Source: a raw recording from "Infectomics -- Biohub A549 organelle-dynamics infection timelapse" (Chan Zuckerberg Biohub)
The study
Live A549 human lung adenocarcinoma cells carrying fluorescent reporters are imaged over time on Mantis, a combined label-free and light-sheet microscope, with or without virus. With this marker the archive holds 45 Zika fields (MOI 5, five wells) and 9 uninfected fields (one well).

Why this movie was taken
It is one field of a systematic collection on organelle dynamics during infection, not chosen for what it shows, so it may be uneventful. Cells in well A3 received Zika virus at MOI 5. Left: fluorescence, green = SEC61B (endoplasmic reticulum), magenta = pAL17 (viral infection reporter). From general knowledge, not the record, such sensors are anchored in the ER and enter the nucleus once cut by the viral protease. Right: label-free phase of the same field, one plane. 57 frames, 30 min apart, 5 h to 33 h after infection (first frame taken as the archive's 'hours post perturbation'); 0.260 µm per pixel. Nine frames are empty in the archive and shown black. Fluorescence is a projection that may miss part of the cells' depth, with gamma 0.7 and fixed contrast; the brightest parts can saturate. Bleaching, drift and focus are uncorrected.

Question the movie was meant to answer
Do the reporter's distribution, the ER and cell shape change over this period, and if so when and in which cells?

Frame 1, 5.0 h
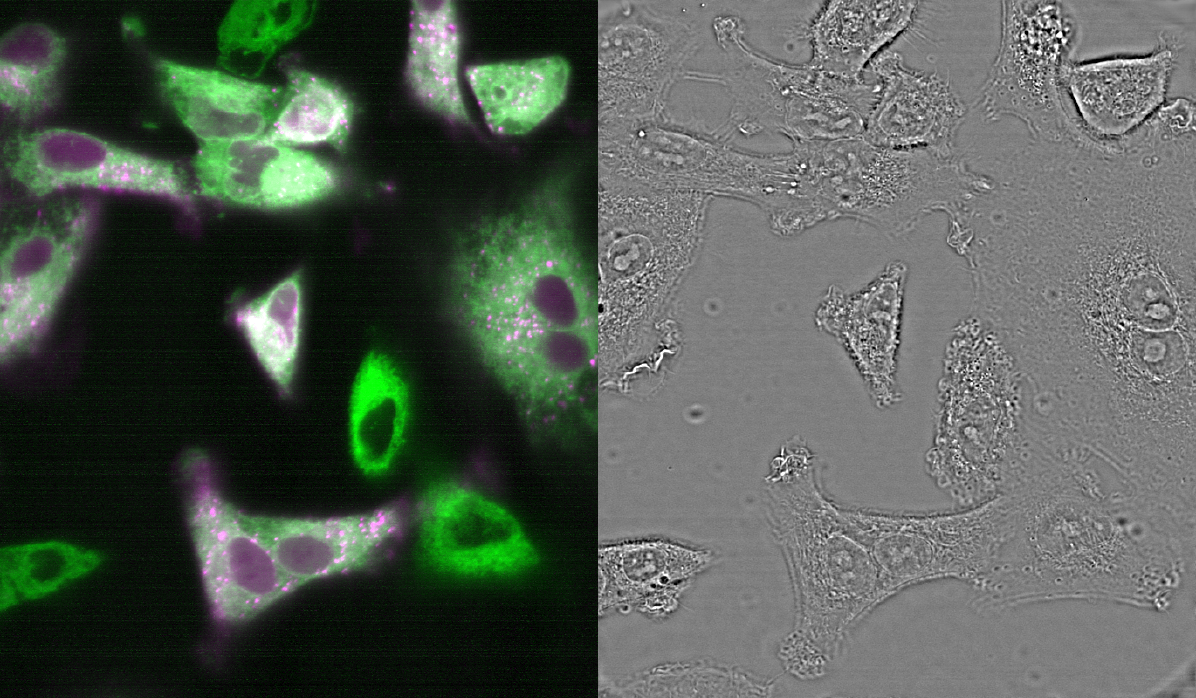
These A549 cells are shown early in a possible Zika infection, before any obvious takeover of the ER. SEC61B, a subunit of the translocon through which new proteins enter the ER, marks a network continuous with the nuclear envelope: it fills the cytoplasm, thins toward the edges of the spread cells and outlines several nuclei. Zika is known from other work to translate its polyprotein on this membrane, cut it partly with NS2B-NS3 protease and fold the ER into replication compartments. If pAL17 works like other ER-anchored sensors, cleavage should release it into the nucleus.

Here pAL17 is mainly cytoplasmic, partly overlapping SEC61B and partly in puncta that may be vesicles, lysosomes or reporter aggregates. Its weak nuclear signal could be baseline leakage or out-of-focus light, so it does not yet show protease activity. Several cells, including the spindle-shaped one near the centre, have strong SEC61B but little pAL17; the reporter could miss infection in them. One clustered cell already holds a dense SEC61B mass beside an indented nucleus, which may be ER crowding, overexpression or cell thickness. Most cells are attached and spread, with nucleoli visible in phase, and two appear to be binucleate, so abnormal form alone cannot be credited to virus.

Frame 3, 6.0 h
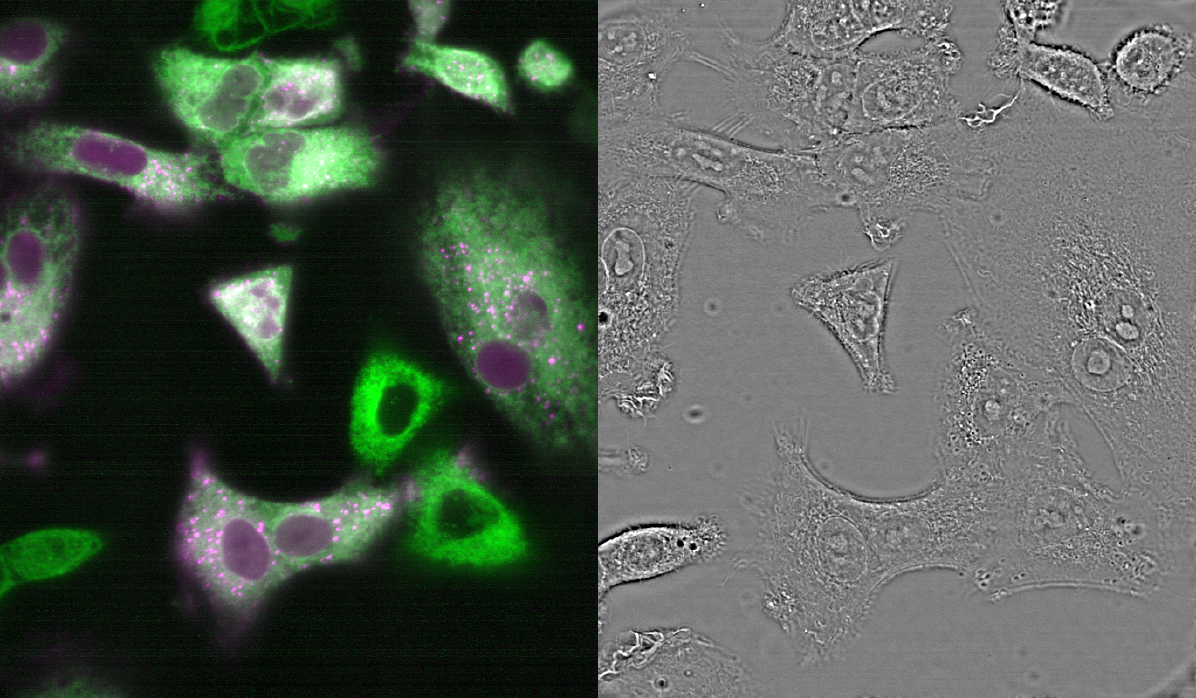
These cells are mainly moving and respreading, with no clear sign of viral protease activity. The spindle-shaped SEC61B-rich cell broadens toward its lower neighbour, and its nuclear outline becomes rounder. This looks like adhesion and cytoskeletal remodelling carrying the ER along, since the ER stays continuous around the nucleus.

At the upper right, one angular cell gives way by 5.5 h to two smaller round cells with similar reporter levels, and by 6.0 h one has elongated while the other is still round. This is probably a division followed by unequal respreading, although no furrow was caught and a neighbour could have moved in. If so, the rounding there is mitotic rather than virus-induced.

In the large binucleate cell the two nuclei shift and the pAL17 puncta spread from a cluster beside them, consistent with mobile vesicles but not proof. pAL17 shows no sustained nuclear gain in any cell. The clustered cell's dense ER mass persists without clearly growing, so it is so far a standing feature, not a response.

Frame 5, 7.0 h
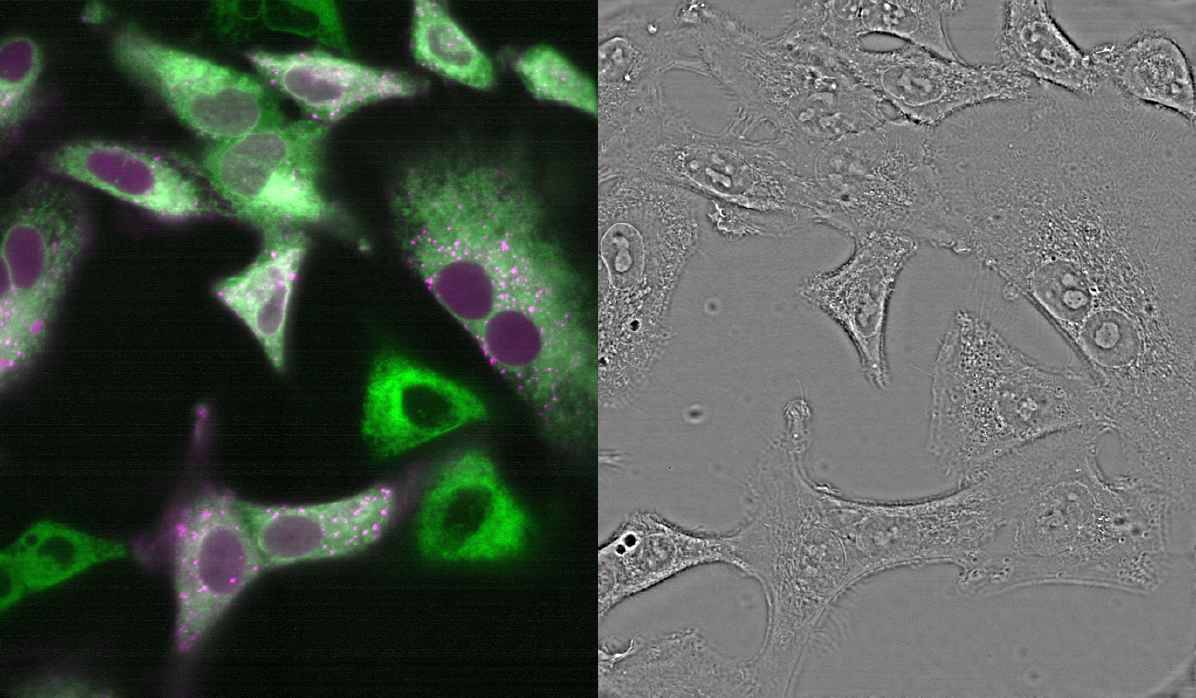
Cell crawling and cell-cell contact still dominate, and I see no convincing viral protease signal. Both cells at the upper right are now flattened and elongated; this recovery supports mitotic rounding over virus-induced rounding. The clustered cell sends a thin extension toward the open space and meets the small triangular cell below. Its SEC61B gathers into a tighter bright mass beside the nucleus as the surrounding cytoplasm thins, so ER is probably being redistributed by the shape change; an early replication site would need to persist and grow.

In the large binucleate cell, both nuclei move to one edge, probably pulled by the cytoskeleton. The upper nucleus shows pAL17 more clearly as overlying SEC61B signal clears, matching its neighbour, so this is probably not new nuclear entry.

The lower "binucleate" cell now shows a seam between its nuclei and may be two cells. Its left part narrows, leaving a thin process with pAL17 but little SEC61B, so some reporter may lie outside the ER.

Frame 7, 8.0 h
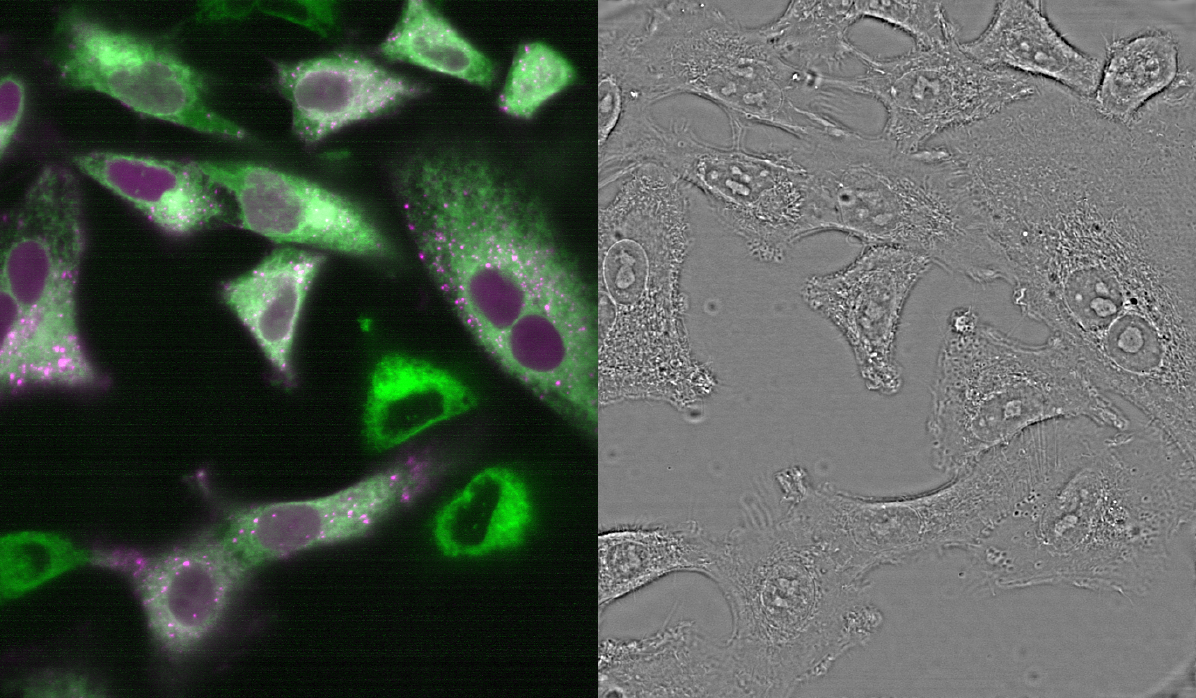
The A549 cells keep crawling and breaking contacts, and ER crowding now appears in a second cell. The clustered cell pulls free of its upper neighbour and stretches into a spindle, and its juxtanuclear SEC61B mass persists without growing. The elongated cell beside it, whose ER was only moderately dense at 7.0 h, gathers SEC61B into a compact mass against a newly indented nucleus, with pAL17 puncta nearby. This could be early virus-driven ER reorganisation, but cell shortening, local thickness or crowding around the centrosome would look similar. Its nucleus already held clear pAL17, so no new cleavage can be inferred.

The lower "binucleate" cell is better read as two cells: their nuclei separate into distinct bodies joined by a narrow contact. The left one's pAL17-bearing process retracts to a remnant, so it was probably a trailing or exploratory protrusion.

In the lower SEC61B-rich cell, detectable ER draws in around the nucleus while phase still shows a broad spread edge, suggesting ER withdrawal from the lamella or peripheral ER too thin to detect.

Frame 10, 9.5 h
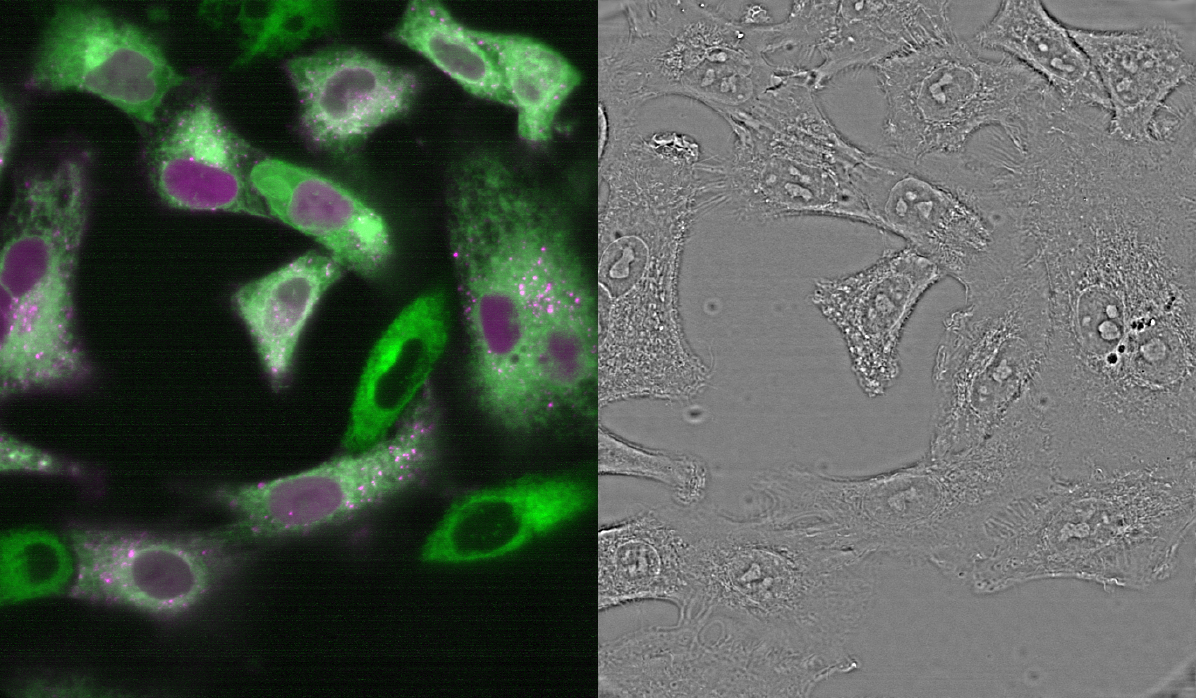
The cells' ER is being remodelled mainly by movement, and a first small rise in nuclear pAL17 appears. In the elongated cell beside the clustered one, nuclear reporter climbs by about 30% between 8.0 and 9.5 h while SEC61B over the nucleus stays the same, so thinner overlying ER does not explain it; release from the ER is possible. Its SEC61B mass moves round to the other side of the nucleus as the cell respreads and the nucleus becomes a smooth oval. The indentation therefore follows cell shape, but the mass itself stays beside the nucleus, so early viral remodelling is not excluded. The central SEC61B-rich cell likewise stretches its dense ER into a strip along its nucleus.

The clustered cell is also worth following. A SEC61B fold crosses its nucleus at 8.5 h, then its trailing tail shortens and a smooth SEC61B-rich lobe sits behind the nucleus by 9.5 h, while the compact mass persists ahead. The lobe could be retracted tail or stacked ER membrane.

In the large binucleate cell, pAL17 puncta and strongly refractile granules gather near the nuclei, probably lysosomes or lipid droplets drawn inward. Its nuclear pAL17 is barely above the 8.0 h level, so it does not yet show import. The two lower cells now separate, confirming they are distinct.

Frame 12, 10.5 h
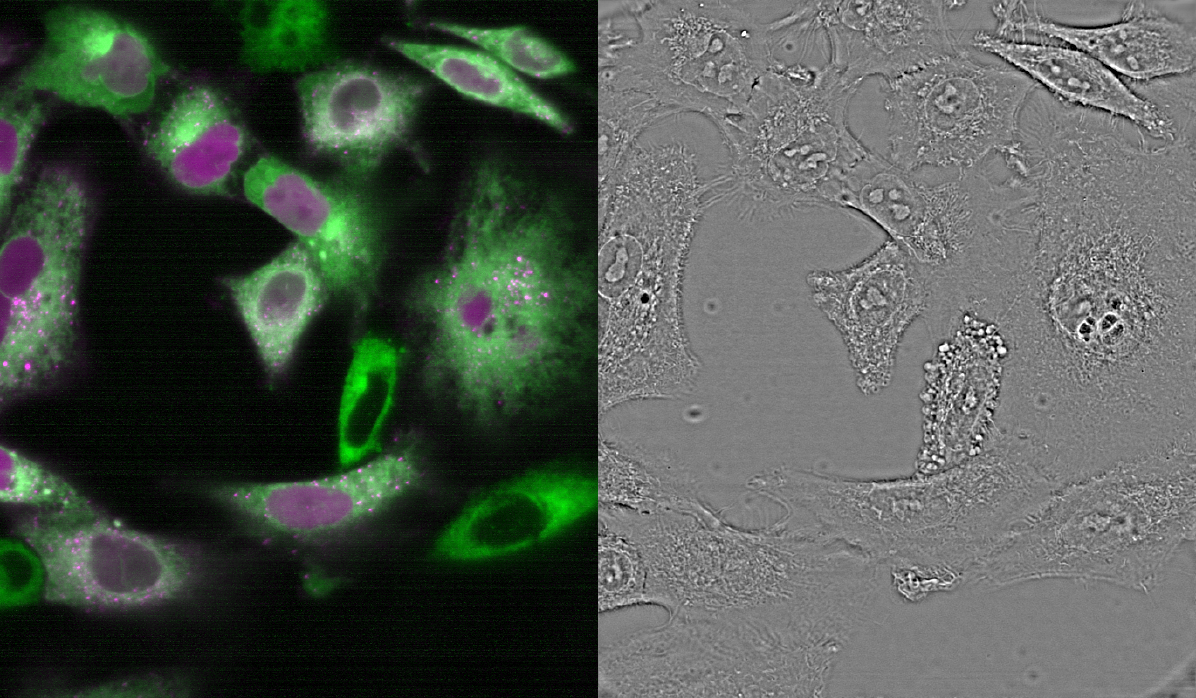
Several nuclei now gain pAL17 together, the first good sign that viral protease is freeing the reporter. In the elongated cell nuclear signal is about 50% above its 8.0 h level; the uncovered nucleus of the large binucleate cell and that of the crescent-shaped lower cell each rise by about a third within the hour, and the clustered cell's nucleus looks clearer. SEC61B over the first three nuclei has not thinned enough to explain this. In uninfected fields nuclear reporter shows no comparable rise over the cytoplasm, and a similar ER-anchored sensor began entering nuclei about 8 h into dengue infection but not in uninfected cells (PMC9640912). Cleavage is therefore the likelier cause, though this sensor's design is assumed.

The central SEC61B-rich cell abruptly contracts and blebs. By 10.0 h small beads line its tip; by 10.5 h it is shorter, with blebs all around its edge, as when actomyosin pressure lifts membrane off the cortex. Its nucleus remains outlined by SEC61B, so death is not established, and with almost no pAL17 it cannot report infection.

The clustered cell respreads past its lower neighbour and its compact SEC61B mass loosens into smaller bodies. In the large binucleate cell, refractile granules give way to larger rounded bodies near ER-free holes, probably swollen or fused vacuoles.

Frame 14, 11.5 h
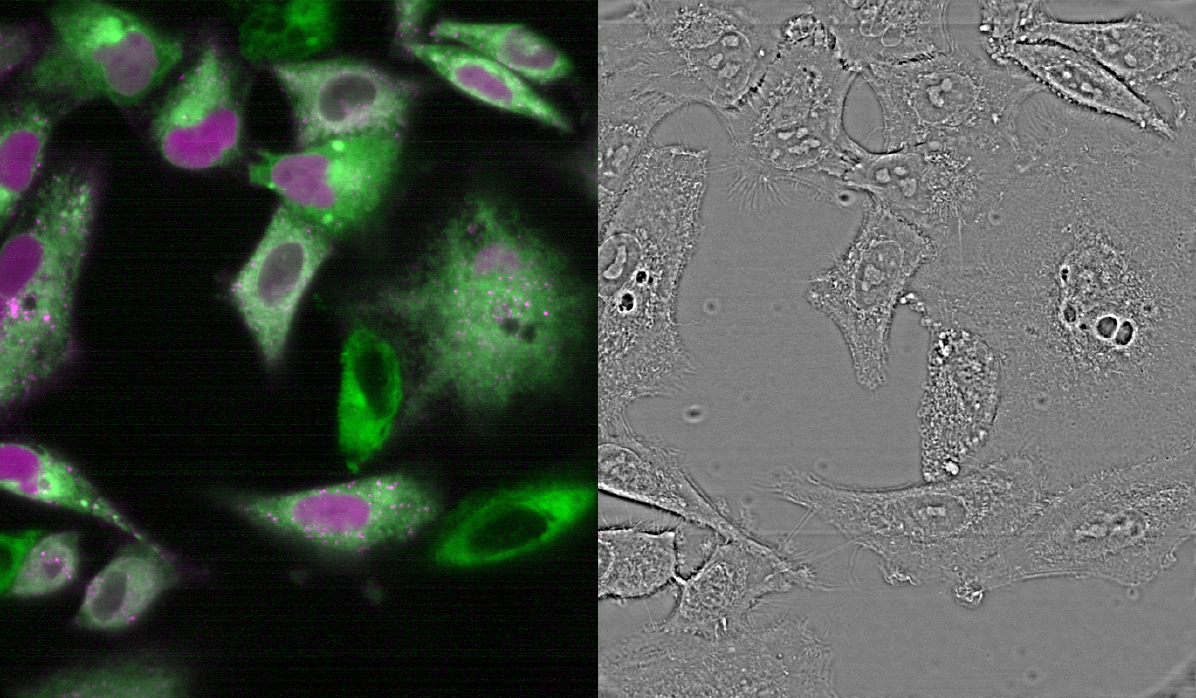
A lower-left cell divides, showing that the cell cycle still runs while reporter release spreads. At 10.5 h it is spread around a smooth nucleus. By 11.0 h it has rounded up on retraction fibres, and its nuclear region is a small, ragged zone excluding SEC61B, as expected around condensed chromosomes. By 11.5 h two small cells, still in narrow contact, share its SEC61B and pAL17, so both markers were partitioned between daughters. Reporter distribution in this pair now reflects mitosis and cannot be read as cleavage.

Nuclear pAL17 keeps rising in cells that are not dividing. In the crescent-shaped cell it gains about another third within the hour; its nucleus shrinks by only about 12% and the SEC61B over it does not thin, so compaction cannot account for the gain and release by protease fits better. The elongated cell and the lower member of the upper-right pair brighten too.

The central SEC61B-rich cell reabsorbs most of its blebs, broadens and keeps an intact nuclear outline, leaving a beaded strand at its upper end. This reversal weakens the apoptosis reading and suggests transient cortical contraction.

The clustered cell's SEC61B bodies thicken again into a mass that indents its nucleus. In the large binucleate cell, vacuoles persist and enlarge in ER-free holes.

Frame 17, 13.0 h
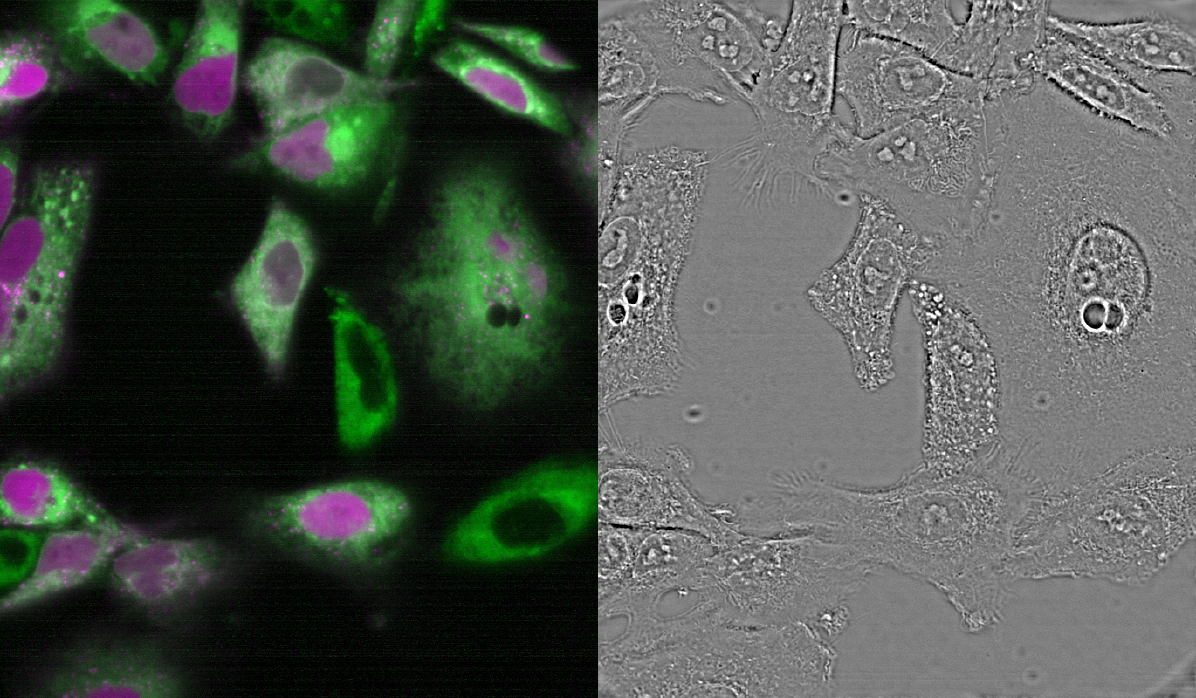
Viral protease activity is now the best reading of nuclear pAL17 in several cells. In the crescent-shaped cell the nucleus holds about twice its 9.5 h level, and over this interval cytoplasmic pAL17 falls by about a third and its puncta dim, as expected if reporter leaves the ER for the nucleus. SEC61B over the nucleus barely changes, so reduced overlap contributes little. Uninfected fields show no such redistribution. The dividing pair respread by 12.0 h and show clearer nuclear pAL17 by 13.0 h, but reporter entry as nuclei re-form after mitosis could contribute.

The left-edge cell remodels its ER most: SEC61B gathers into bright bodies toward its upper end as its nuclear pAL17 rises by about a quarter, while ER-free vacuoles multiply beside the nucleus. Zika replication compartments elsewhere begin as scattered ER clusters that later merge near the nucleus, though in HeLa cells from about 16 h (PMC10754076), so these may be an early stage; stress-induced stacking is an alternative.

In the large binucleate cell, small vacuoles give way to two large ones, probably by fusion or swelling, and puncta thin out.

The central SEC61B-rich cell loses its blebs and flattens, so it survived its contraction. The clustered cell's dense ER persists.

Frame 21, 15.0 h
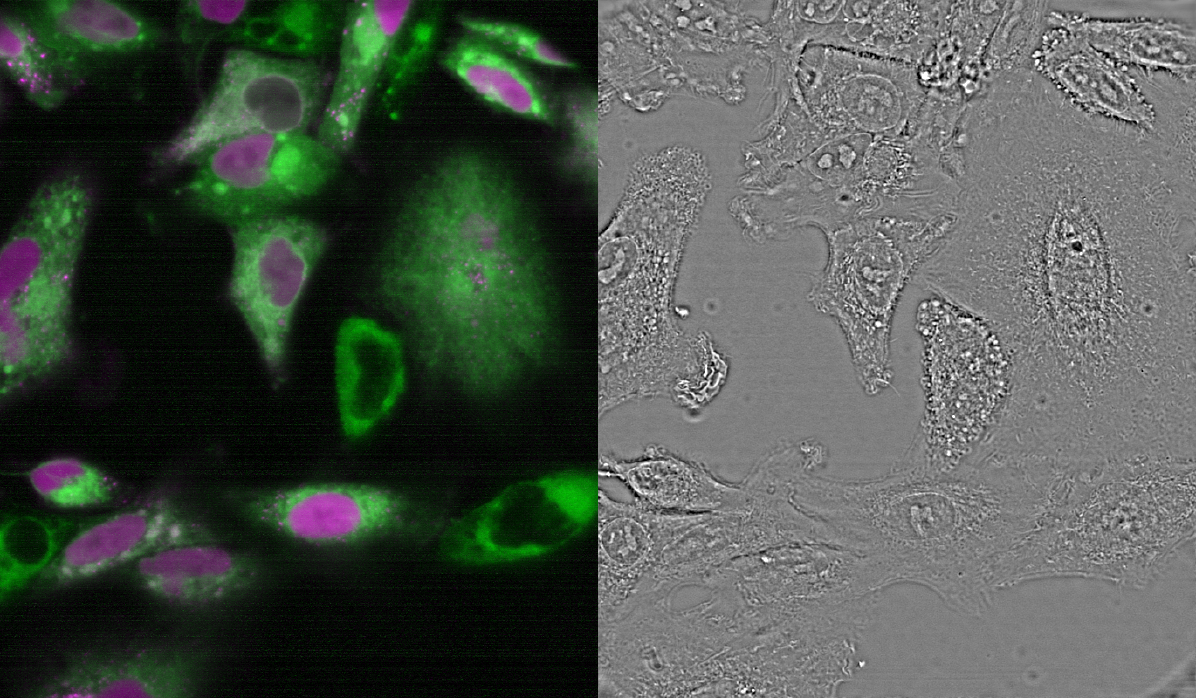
Vacuole formation in these cells is reversible. In the large binucleate cell the two big vacuoles drop to one main body by 14.0 h and are nearly gone by 15.0 h, and the left-edge cell's ER-free holes have largely closed by 14.0 h. Shrinkage by fluid loss or emptying fits better than progressive virus-driven vacuolation.

The clustered cell's SEC61B mass stays dense in its nuclear indentation while its lamella extends, beads at the tip and pulls back. Dense SEC61B bodies occupy about 3% of the ER-positive area here but only 0.3 to 1.4% in uninfected fields, so viral remodelling has become likelier than overexpression-driven stacking in general, although this cell already had a mass at 5.0 h. In the lower-right SEC61B-rich cell, ER gathers beside the nucleus within 30 min, too recent to interpret.

Nuclear pAL17 levels off in the crescent-shaped cell and remains clear in the earlier daughters, so it is not a brief fluctuation, whereas the cell above the clustered one keeps a pAL17-poor nucleus; infection or protease onset is uneven between cells. The far-left cell rounds, its nuclear pAL17 drops by 14.0 h and then returns in a smaller cell; mitosis is likely, though only one daughter is clearly visible.

